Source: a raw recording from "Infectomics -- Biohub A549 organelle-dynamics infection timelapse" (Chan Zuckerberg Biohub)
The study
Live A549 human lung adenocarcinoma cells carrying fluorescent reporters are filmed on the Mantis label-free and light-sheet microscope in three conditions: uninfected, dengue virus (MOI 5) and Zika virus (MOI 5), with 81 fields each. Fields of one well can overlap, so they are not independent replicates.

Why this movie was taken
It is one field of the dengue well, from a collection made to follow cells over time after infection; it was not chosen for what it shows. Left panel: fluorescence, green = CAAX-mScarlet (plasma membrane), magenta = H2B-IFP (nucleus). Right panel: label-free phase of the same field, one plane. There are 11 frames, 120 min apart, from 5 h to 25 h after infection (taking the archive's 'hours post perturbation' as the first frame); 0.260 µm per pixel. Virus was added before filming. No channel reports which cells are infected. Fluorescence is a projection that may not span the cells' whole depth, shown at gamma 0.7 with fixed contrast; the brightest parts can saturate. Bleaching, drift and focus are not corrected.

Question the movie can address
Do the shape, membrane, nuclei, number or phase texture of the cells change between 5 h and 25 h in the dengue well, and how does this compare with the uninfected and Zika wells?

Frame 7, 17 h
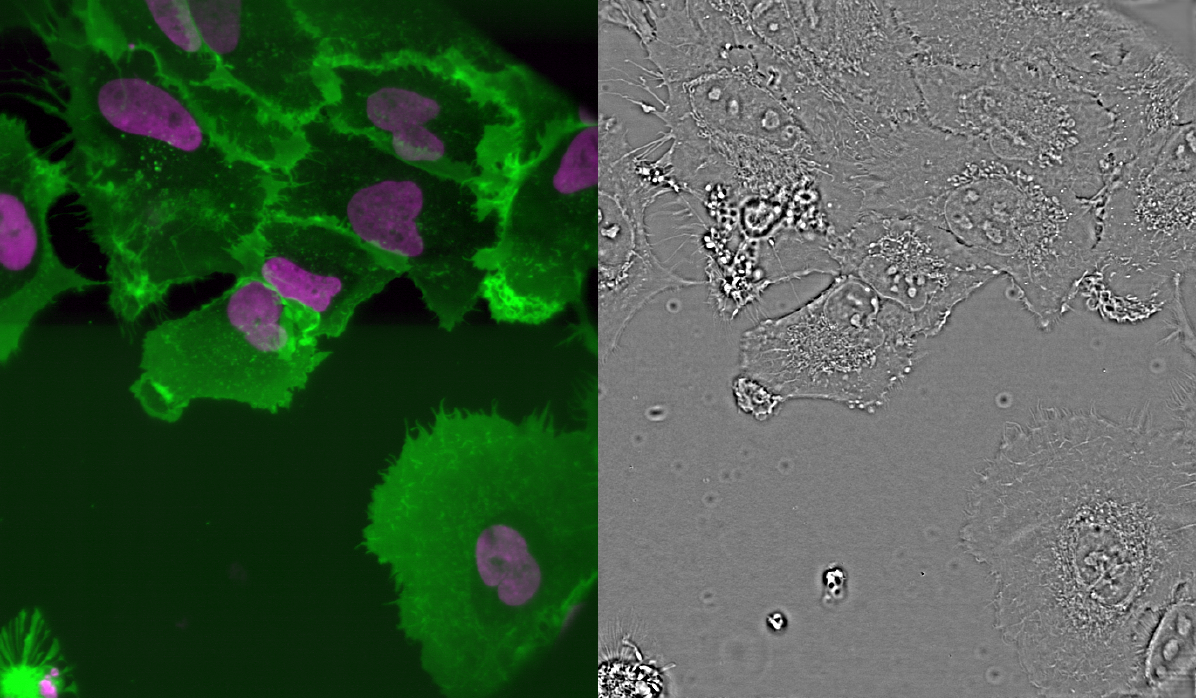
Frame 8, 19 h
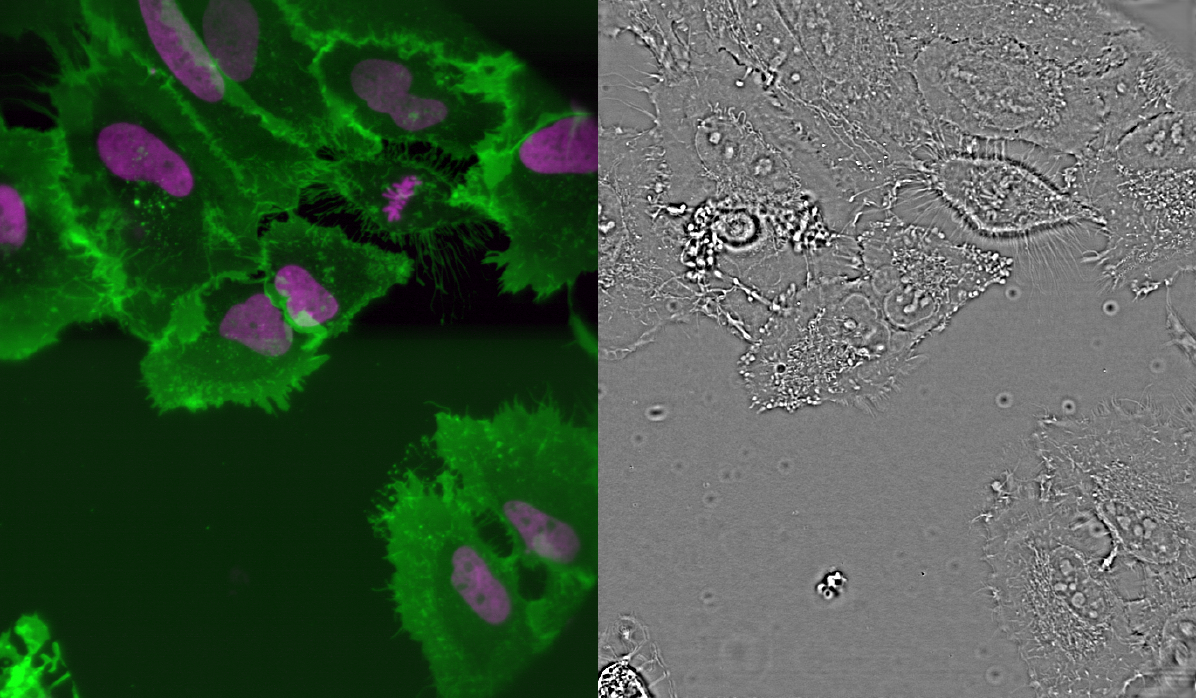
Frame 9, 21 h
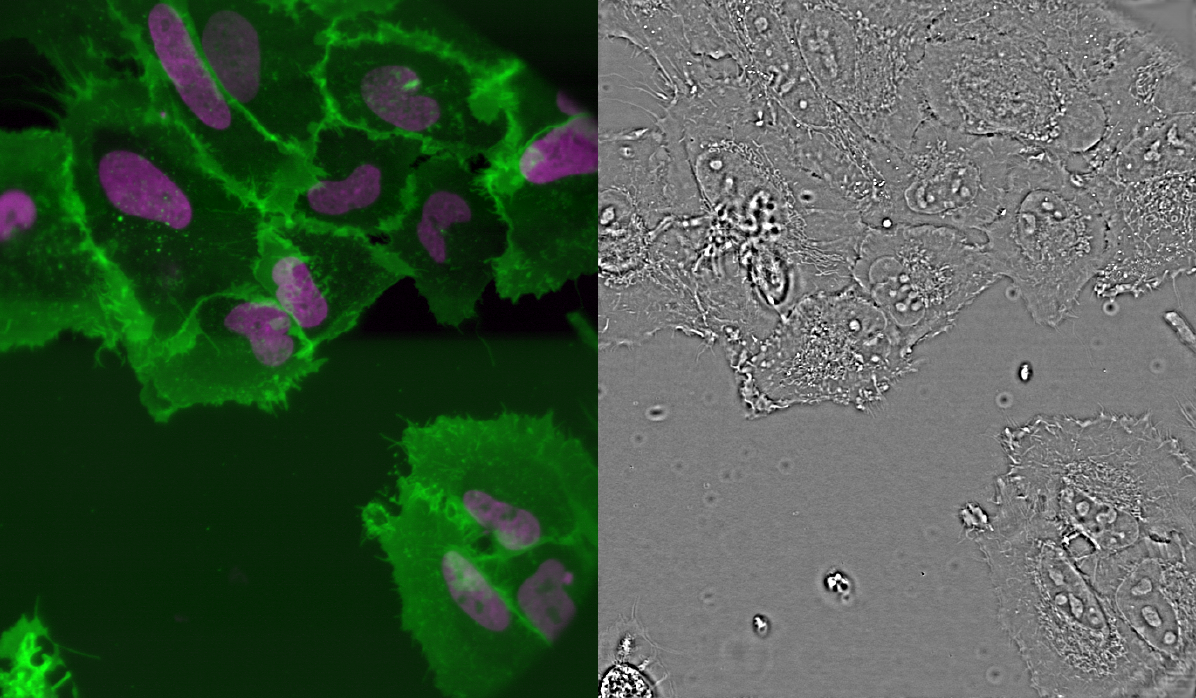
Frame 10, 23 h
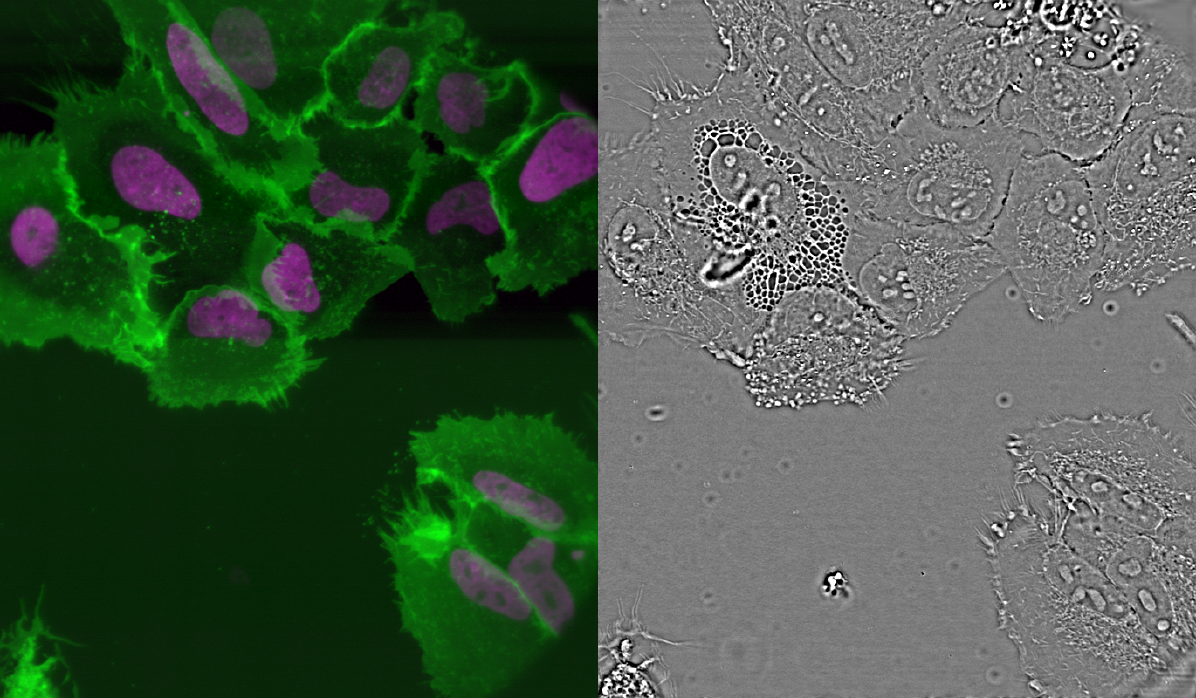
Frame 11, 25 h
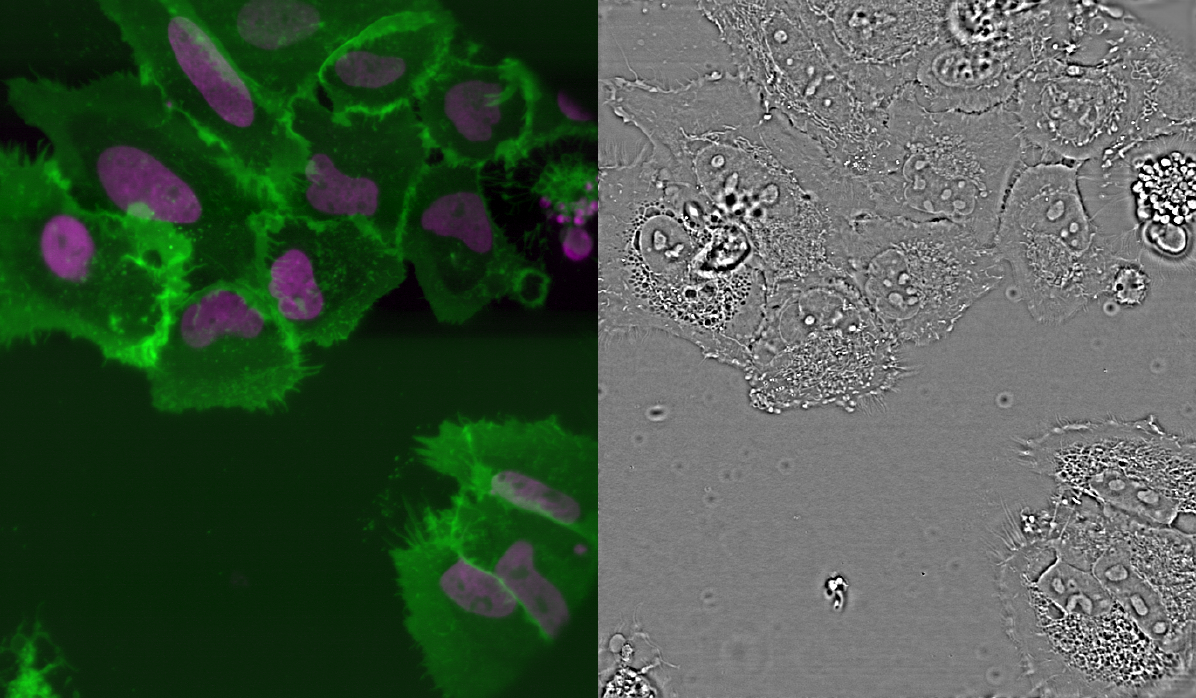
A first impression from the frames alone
Foamy vacuolation appears late, is asynchronous between cells, and largely clears within one frame interval. Frames: at 23 h one attached cell is packed with phase-defined compartments around a spared, smooth nucleus. By 25 h it has mostly cleared, while a neighbour and non-contiguous island cells are foamy. According to the notes, three uninfected fields lack packed foam. Knowledge: flaviviruses remodel ER, and ER-derived vacuoles are described in Zika-infected cells. Inference: a transient organelle-swelling episode that cells enter at different times and survive, rather than a terminal state. Infection status is unknown.

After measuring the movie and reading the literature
Two foamy cells look normal two hours later
Late in the dengue-exposed well, six attached cells filled with tightly packed bubbles around an intact nucleus; the only two seen early enough to follow (2 of 2) had lost the bubbles two hours later and were still attached, but why it happens is untested.

Tests this claim needs and could not have: z-stacks, organelle and infection markers, and finer or later frames. What follows is therefore about appearance and timing.

At 23 h one attached cell in the dengue-exposed well is packed with pale-walled compartments around a smooth nucleus. At 21 h the same zone held filamentous texture; at 25 h that texture is back, while its left neighbour and cells of a separate island are foamy. Void area near the first cell's nucleus goes 263, 1377, 282 px. An overlapping field of the same well holds a second cell with the same course, 224, 998, 238 px, and another that foams at 25 h. In all, six cells foam; two could be followed afterwards and both (2 of 2) cleared while attached with intact nuclei. The other four are foamy when filming ends.

Background contrast is steady and nuclei stay sharp through clearing, so a display change or gross defocus is unlikely. The fluorescence projection did not create the foam, which is in the phase plane, but it could hide membrane reporter on the vacuoles. Because phase is one plane, vacuoles leaving that plane remain possible (about 10%).

Several results cut against a dengue-specific reading. Foam appears in one patch of one well; the third dengue field and the Zika field lack it. Two uninfected fields also lack it, but viewing was unblinded. The counter also scores corpses and granular cells, so the 25 h foam rests on the images. Four of the six cells have dead or dying neighbours or remnants at or near them. That favours a trigger from dying cells, as with BK polyomavirus, where swollen endolysosomes form transiently beside lysed cells. Against it, remnants sat at the first cell's site for hours beforehand and none touches the island cells in view.

ER swelling, the first reader's idea, is plausible because dengue expands the ER and Zika produces ER vacuoles, though these precede death. It is no better tested than endolysosomal swelling, and local stress is a further rival.

No paper accompanies the record. Since transient virus-associated vacuolization is already published, what remains new is narrow: two A549 cells in a dengue-exposed well cleared within one two-hour interval. The archive's z-stacks and the other fields of the three wells would be the decisive next look.

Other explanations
1. Endolysosomal overload after uptake of virus or debris from dying neighbours (about 35%). For: corpse material lies on A and beside B; a neighbour of C is collapsed at 21-23 h and a blebbing corpse touches C at 25 h; corpses lie near D at 25 h; BK polyomavirus does this beside lysed cells. Against: remnants were at A's site for hours before foam, and no corpse touches the island cells in view. This is nearly as good as ER swelling.
2. Local osmotic, handling or imaging stress (about 20%). For: all foam is in two adjoining fields at the last two time points. Against: neighbours differ and swap state; background contrast is steady.
3. Terminal paraptosis (about 10% for A and C). Against: both cleared and stayed attached for the one interval available. B, D and the island cells cannot be judged.
4. Methuosis/macropinosomes (about 7%). Against, weakly: no CAAX honeycomb, phase-CAAX correlation 0.05 in A and C when foamy; the projection could hide one.
5. Vacuoles moved out of the phase plane (about 10%). Against: nuclei and texture stay in focus. Not excluded without the z-stack.
6. Swollen mitochondria (about 10%); same zone, no marker.
The percentages mix organelle, trigger and outcome and do not sum to one.

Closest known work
Nearest opened: PMC11581322 (passages). BK polyomavirus causes transient vacuolization in a fraction of renal epithelial cells, apparently harmless, with a late wave beside lysed cells. Same: reversible, patchy, label-free time-lapse, near dying cells. Differs: other virus and cell type, endolysosomal identity proven, most early vacuoles cleared by 36 h. Left as new: only that two A549 cells in a dengue-exposed well did something similar and cleared within one 2 h interval.
PMC6971992 (opened, passages), review citing Monel 2017 (not opened): Zika, massive ER-derived vacuoles leading to paraptosis-like death. Same look in words; terminal rather than reversible.
PMC9555206 (opened, passages): Zika-infected neural progenitors, 88% vacuole-positive, fixed samples.
PMC9640912 (opened, passages): ER signal expands in live dengue-infected U2OS cells; the passages read mention no swollen vacuoles.
PMC8121593 (abstract only): vacuolated monocytic phagocytes in dengue-exposed blood.
PMC9267113 (abstract only): drug-induced methuosis in A549.

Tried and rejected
A blob-cluster detector missed the fine 25 h foam in the main movie (17 px) and was dropped. A dark-pixel fraction did not separate foam from refractile control cells, and its output was cut before the Zika field. A first background patch fell on cells and a first overlap template fell off the shared region (redone). Phase-image overlap itself matched poorly (0.11-0.27); overlap rests on H2B and on matching nuclei. High counts in 003000 upper left (50 voids at 23 h) are granular cytoplasm and the Zika 23 h peak is a corpse. The polygonal pattern in uninfected 006008 is a multilobed nucleus with small bodies. Phase-CAAX correlation was near zero in foamy and non-foamy cells alike, so it says little. A third uninfected field and another dengue field could not be opened.

